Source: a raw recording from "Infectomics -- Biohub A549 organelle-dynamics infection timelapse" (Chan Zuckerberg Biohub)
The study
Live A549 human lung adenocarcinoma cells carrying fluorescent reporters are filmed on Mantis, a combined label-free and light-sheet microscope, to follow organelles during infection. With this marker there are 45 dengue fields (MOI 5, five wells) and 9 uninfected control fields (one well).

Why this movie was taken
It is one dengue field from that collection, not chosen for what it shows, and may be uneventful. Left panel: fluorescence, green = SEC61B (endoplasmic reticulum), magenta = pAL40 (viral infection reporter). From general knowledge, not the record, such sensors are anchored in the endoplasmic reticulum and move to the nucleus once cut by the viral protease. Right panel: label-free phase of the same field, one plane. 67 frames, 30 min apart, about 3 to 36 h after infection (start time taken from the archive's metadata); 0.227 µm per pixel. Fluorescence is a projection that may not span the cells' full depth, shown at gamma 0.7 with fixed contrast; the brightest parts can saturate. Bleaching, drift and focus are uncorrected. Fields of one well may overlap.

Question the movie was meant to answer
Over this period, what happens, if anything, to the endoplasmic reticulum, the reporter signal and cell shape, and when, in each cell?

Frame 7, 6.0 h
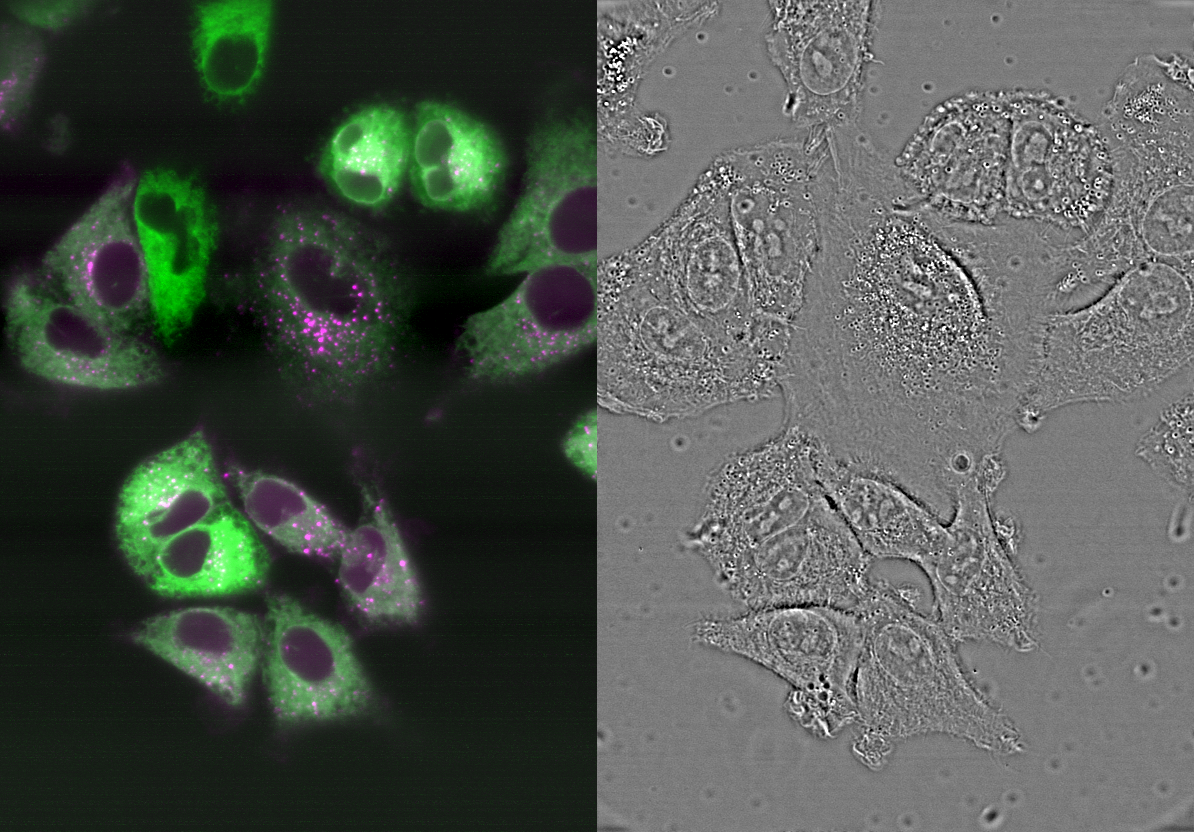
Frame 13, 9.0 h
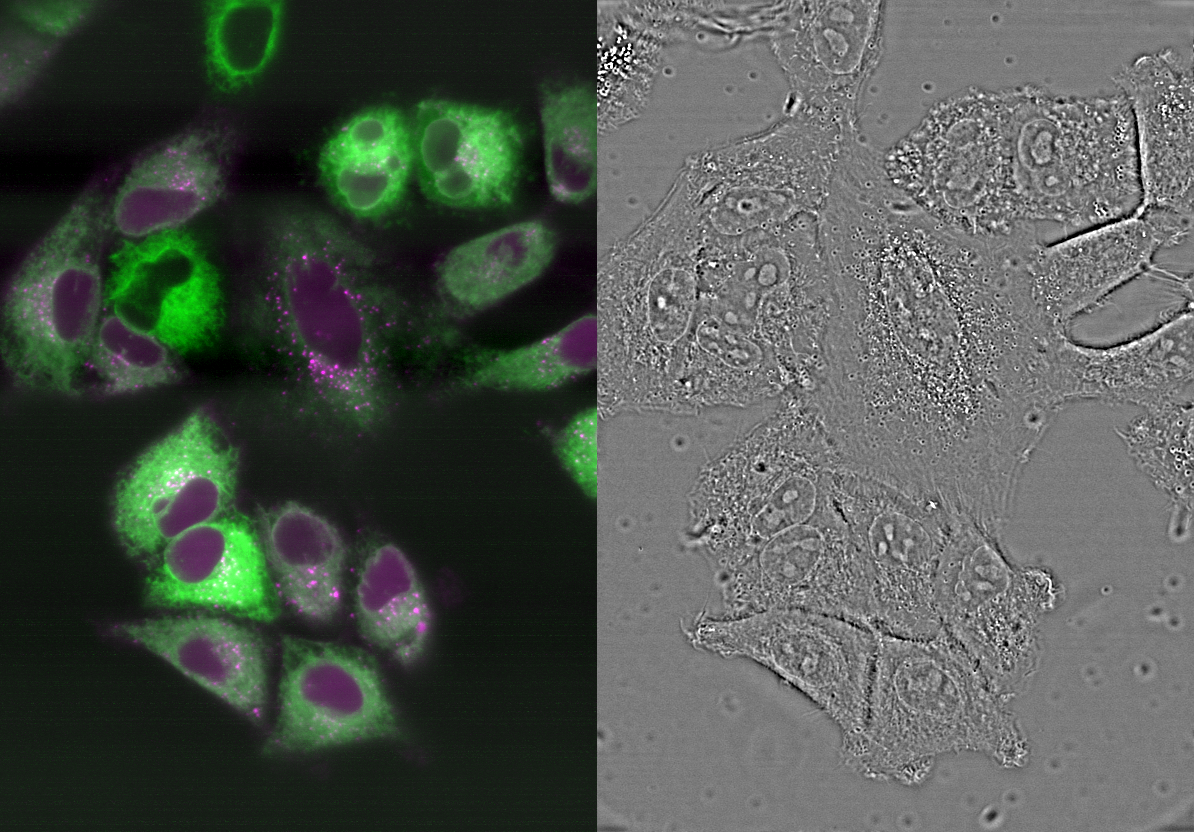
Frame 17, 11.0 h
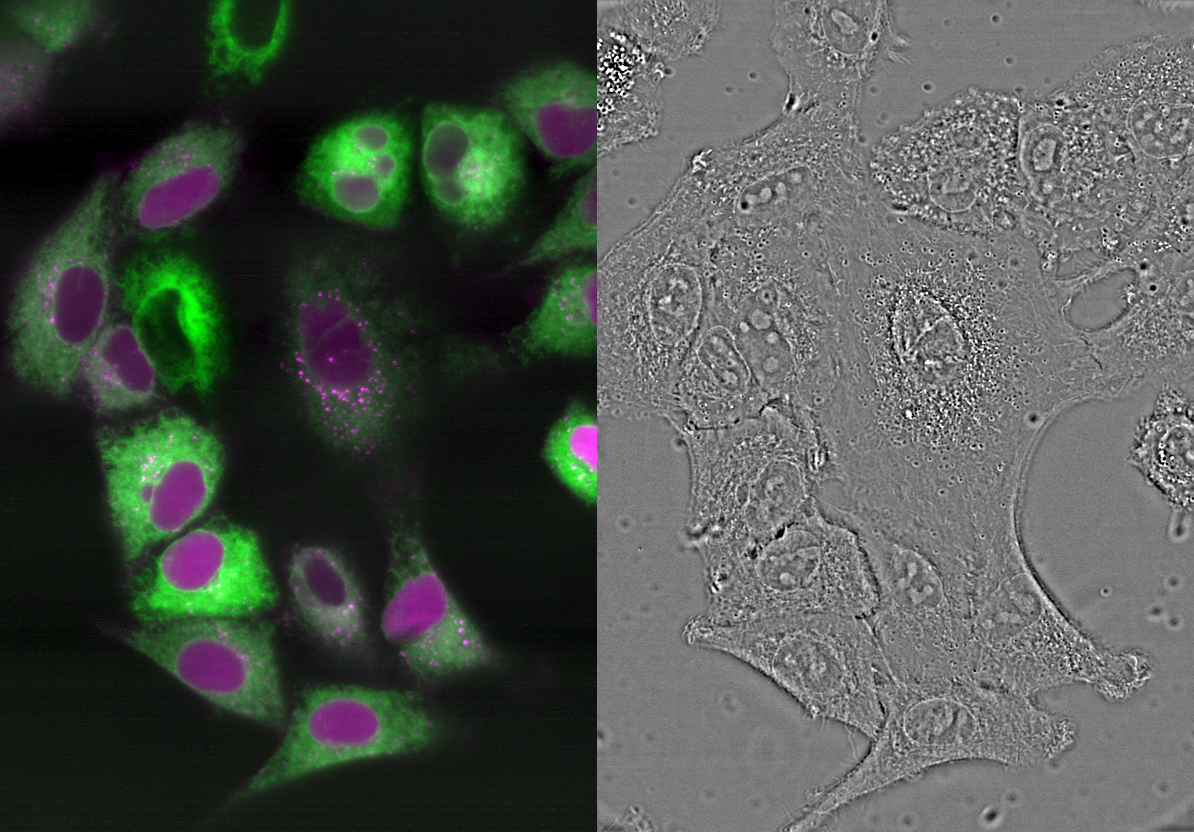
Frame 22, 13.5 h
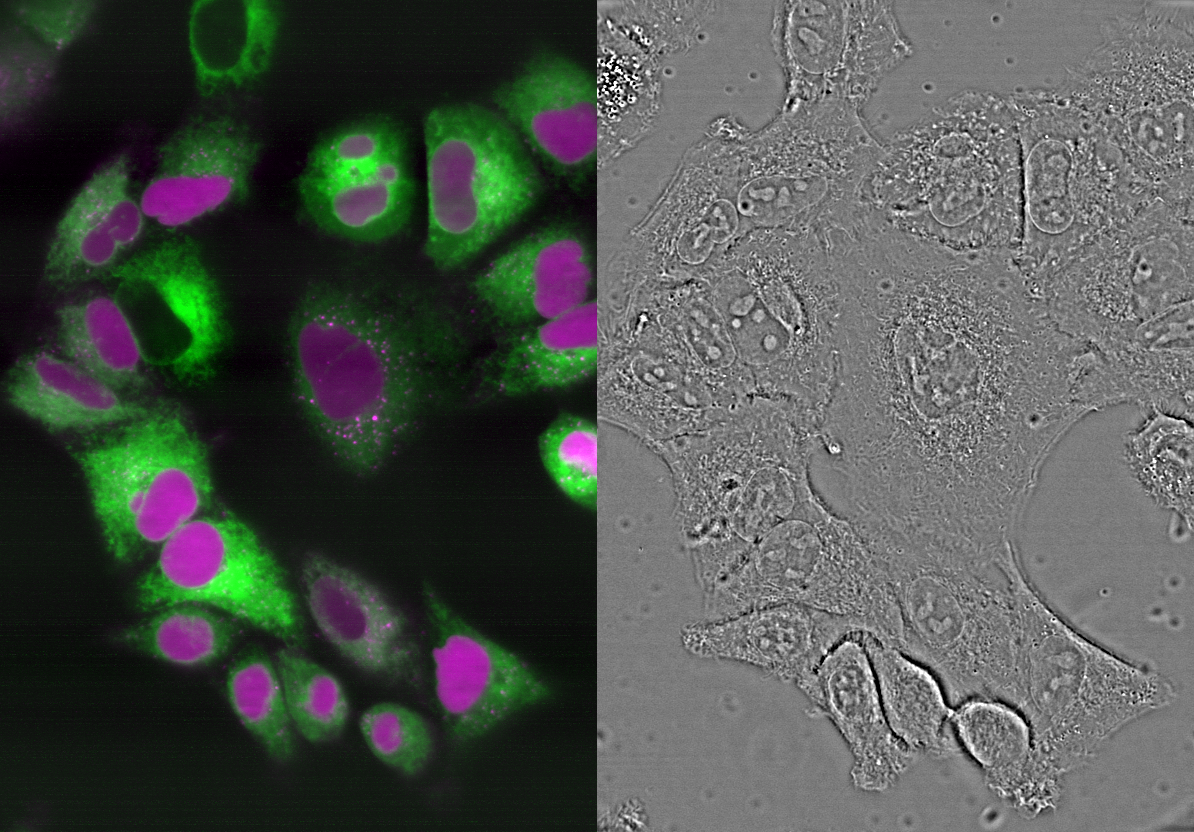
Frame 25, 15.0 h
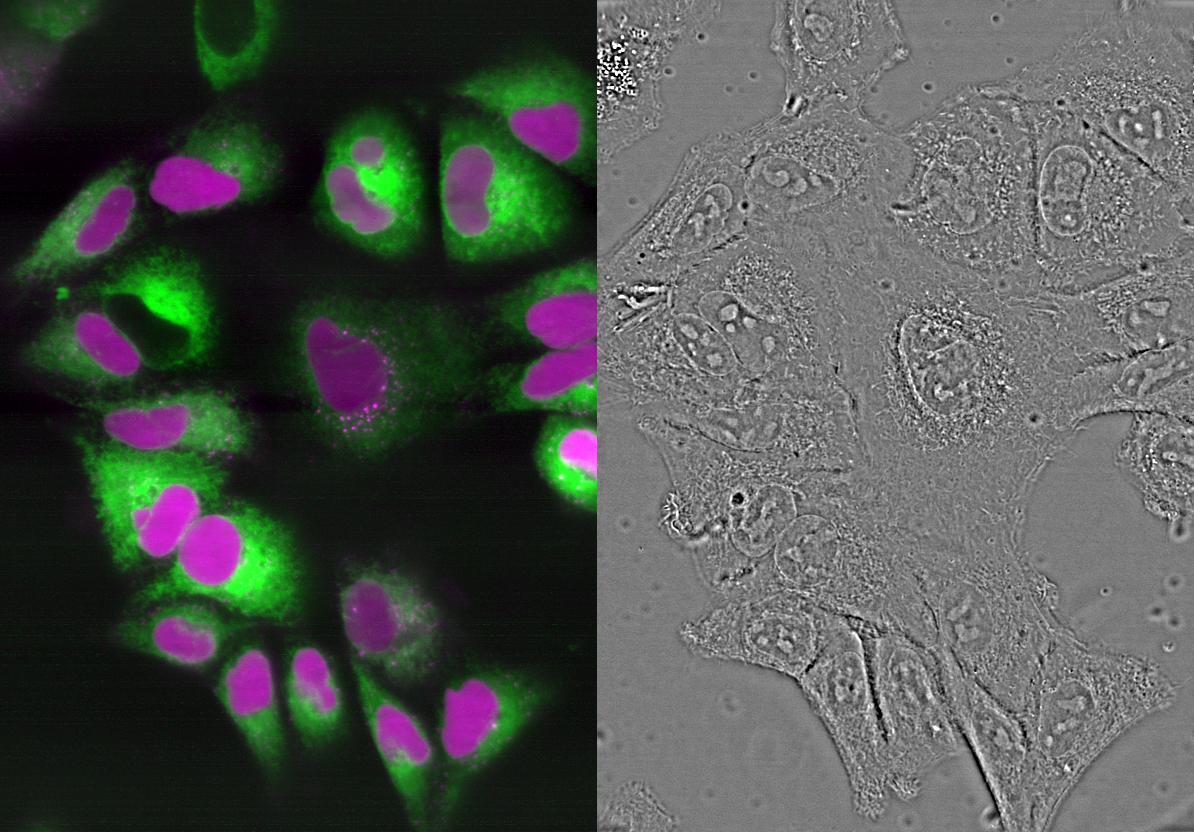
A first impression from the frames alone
Sister cells born at 5.0 h start releasing reporter about 4 h apart. Seen: the late 'dim' cell and the early 'rightmost' cell, treated as unrelated neighbours in the notes, trace back frame by frame to the same mitosis (rounded at 4.5 h, two cells by 5.0 h). At 6.0 h their nuclei are similarly faint. By 11.0 h one nucleus is bright while its sister is still dim with reporter in the cytoplasm; the dim one rises only from about 12.5-13 h and nearly catches up by about 17.5-19.5 h. The late sister visibly carries uncut cytoplasmic sensor, so missing sensor does not explain the lag. Inference: shared mother, similar age and similar starting reporter narrow the cause to unequal partition of incoming genomes or early replication sites at mitosis, infection of one or both after 5 h, or chance in how fast replication takes off. This is a natural sister-pair test of what sets infection timing.

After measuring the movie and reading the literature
Newborn sister cells show dengue activity hours apart
In one of eight measured sister pairs, two lung cells born from a single division about 5 hours after dengue virus was added switched on an infection reporter more than 4 hours apart; the other seven pairs differed by about half an hour to two hours.

Dengue-infected cells release this reporter into the nucleus at different times. Does a shared mother fix that timing? The tests that would settle cause, counting viral genomes in newborn sisters or stopping entry before division, cannot be run on these movies.

What is seen: one cell rounds up at 4.5 h and is two at 5.0 h, in fluorescence and phase. The daughters were followed frame by frame through takeoff without a swap. The right daughter's nuclear/cytoplasmic ratio passes 1.5 at 9.9 h, its sister's at 14.6 h. Four thresholds give lags of 4.3-5.2 h, and a 4.7 h shift aligns the curves. After takeoff both rise alike and reach similar plateaus, so the late cell is delayed rather than slow. It holds uncut sensor during the delay. The first reader's observation is confirmed.

How common is it? This is 1 of 8 measured pairs in four fields with a lag of 4 h or more. The other seven lag by 0.4-2.1 h at the same threshold, and none of the four other dengue movies repeats the large lag. Four of 8 pairs lag by 1 h or more. Sister gaps were not distinguishable from gaps between non-sisters (medians 0.94 and 1.2 h; p 0.84), but eight pairs with reused comparison cells cannot exclude a moderate family resemblance. One uninfected field shows no nuclear build-up.

Could processing produce it? The fluorescence is a projection that may miss part of a cell, so absolute nuclear brightness could be biased. The ratio difference (3.0 against 0.66 at 11 h), with matching loss of cytoplasmic reporter in the early cell only, makes this unlikely. The 30-minute interval limits lag precision to about half an hour. Gamma was undone before measuring.

What is untested: cause. Unequal inheritance of genomes, infection after division, and chance or host-state differences all fit. The early sister had 1.29 times the reporter and more bright puncta at birth, in one frame, and the late sister's nucleus looked narrower during its delay. So the sisters were not identical, which weakens the claim that a shared origin narrows the cause. Whether inoculum was removed is not recorded.

No paper accompanies the record. The nearest work opened, FlavER (PMC9640912), measured per-cell half-maximum times with a similar reporter; the passages read contain no sister comparison. Variable onset is known for other viruses (abstracts). Eight searches found no dengue sister-pair study, a limited search. What remains new is one clean 4.7 h sister lag and a small eight-pair comparison: a new case of known variability.

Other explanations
Rivals 1-3 are mechanisms within the general account and cannot be separated with these data.
1. Unequal inheritance of incoming genomes or early replication sites (about 30%). For: E had more total reporter (1.29x) and more bright puncta (2.4x), in one frame; puncta are not known to be viral. Against: overall material nearly equal; if template doubles about hourly (inference, not measured), a modest inequality cannot give 4.7 h, so near all-or-none inheritance would be needed.
2. Late sister infected separately after 5 h (about 25%). For: D's ratio does not rise until 12.5 h, then follows E's curve. Against: MOI 5 makes early infection likely; whether inoculum stayed on is not recorded.
3. Chance in replication takeoff, or differing host state after birth (about 35%). For: sister gaps resemble non-sister gaps; D's nucleus looks smaller and narrower during the delay. Against: this lag is an outlier among the 8 pairs.
4. Focus, depth, missing sensor or tracking swap (about 5%). Against: similar focus measures, reciprocal cytoplasmic loss, visible sensor, continuous tracks. The projection may not span the cells, so absolute nuclear brightness could be biased, but an N/C ratio of 0.66 against 3.0 is hard to produce that way.
5. Slower cleavage or import in D (under 5%). Against: similar rise and plateau once started.

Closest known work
Nearest, PMC9640912 (FlavER; opened at matching passages only): same reporter principle with live dengue imaging; nuclear signal per cell and time to half-maximum for 23 infected U2OS cells, no rise in 12 mock cells. Its caption says Figure 7D shows the individual half-maximum times. Left as new: following both daughters of one division; no sister comparison appeared in the passages returned.
PMC8402812 (review; opened at matching passages): cell state, cell cycle and stochasticity as sources of infection variability; no sister pairs in what was returned.
PMC12197577 (review of live Flaviviridae imaging; opened): no match for sister, daughter cell, division, mitosis or heterogene.
Not opened, abstracts only: PMC5671993 (HSV-1 onset varies by more than 3 h between cells); PMC5094736 (HIV, more infections per cell gives earlier onset); PMC8100109 (poliovirus single-cell kinetics); PMC6418128 (uninfected sisters strongly correlated in transcription).

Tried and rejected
Not done or not possible: automated tracking of all cells or all 45 fields; sister pairs tracked individually in the control; viral genome or entry measurement.
Against the reading, or weaker than it looks:
- Lags depend on the measure. At N/C 1, 1.5, 2 and twice baseline: main second pair 2.2, 1.2, 1.6, 0.8 h; A4 pairs 1.7, 2.1, 2.0, 2.1 h, then 0.6, 1.6, 1.9, 2.0 h, then 1.1, 0.4, 0.5, 0.0 h; A3 pairs 0.1, 0.4, 0.3, 1.2 h and 1.1, 0.5, 0.5, 0.0 h; B3 0.5, 0.7, 0.5, 0.5 h. Only the main pair exceeds 2.2 h on any measure.
- The A3 pair born about 4.5 h looks very different by eye, but the sisters carry different reporter amounts.
- One A3 pair has a low-reporter sister, one A4 pair and the B3 pair lie near the field edge, and one A4 pair was born at 10 h, possibly after early infection events.
- D, E and two neighbours were measured with masks, the others with discs and rings.
- A first doubling fit (2.5 and 4.3 h) used a bad window and was replaced. Frame 6 size measurement merged both cells and was dropped.

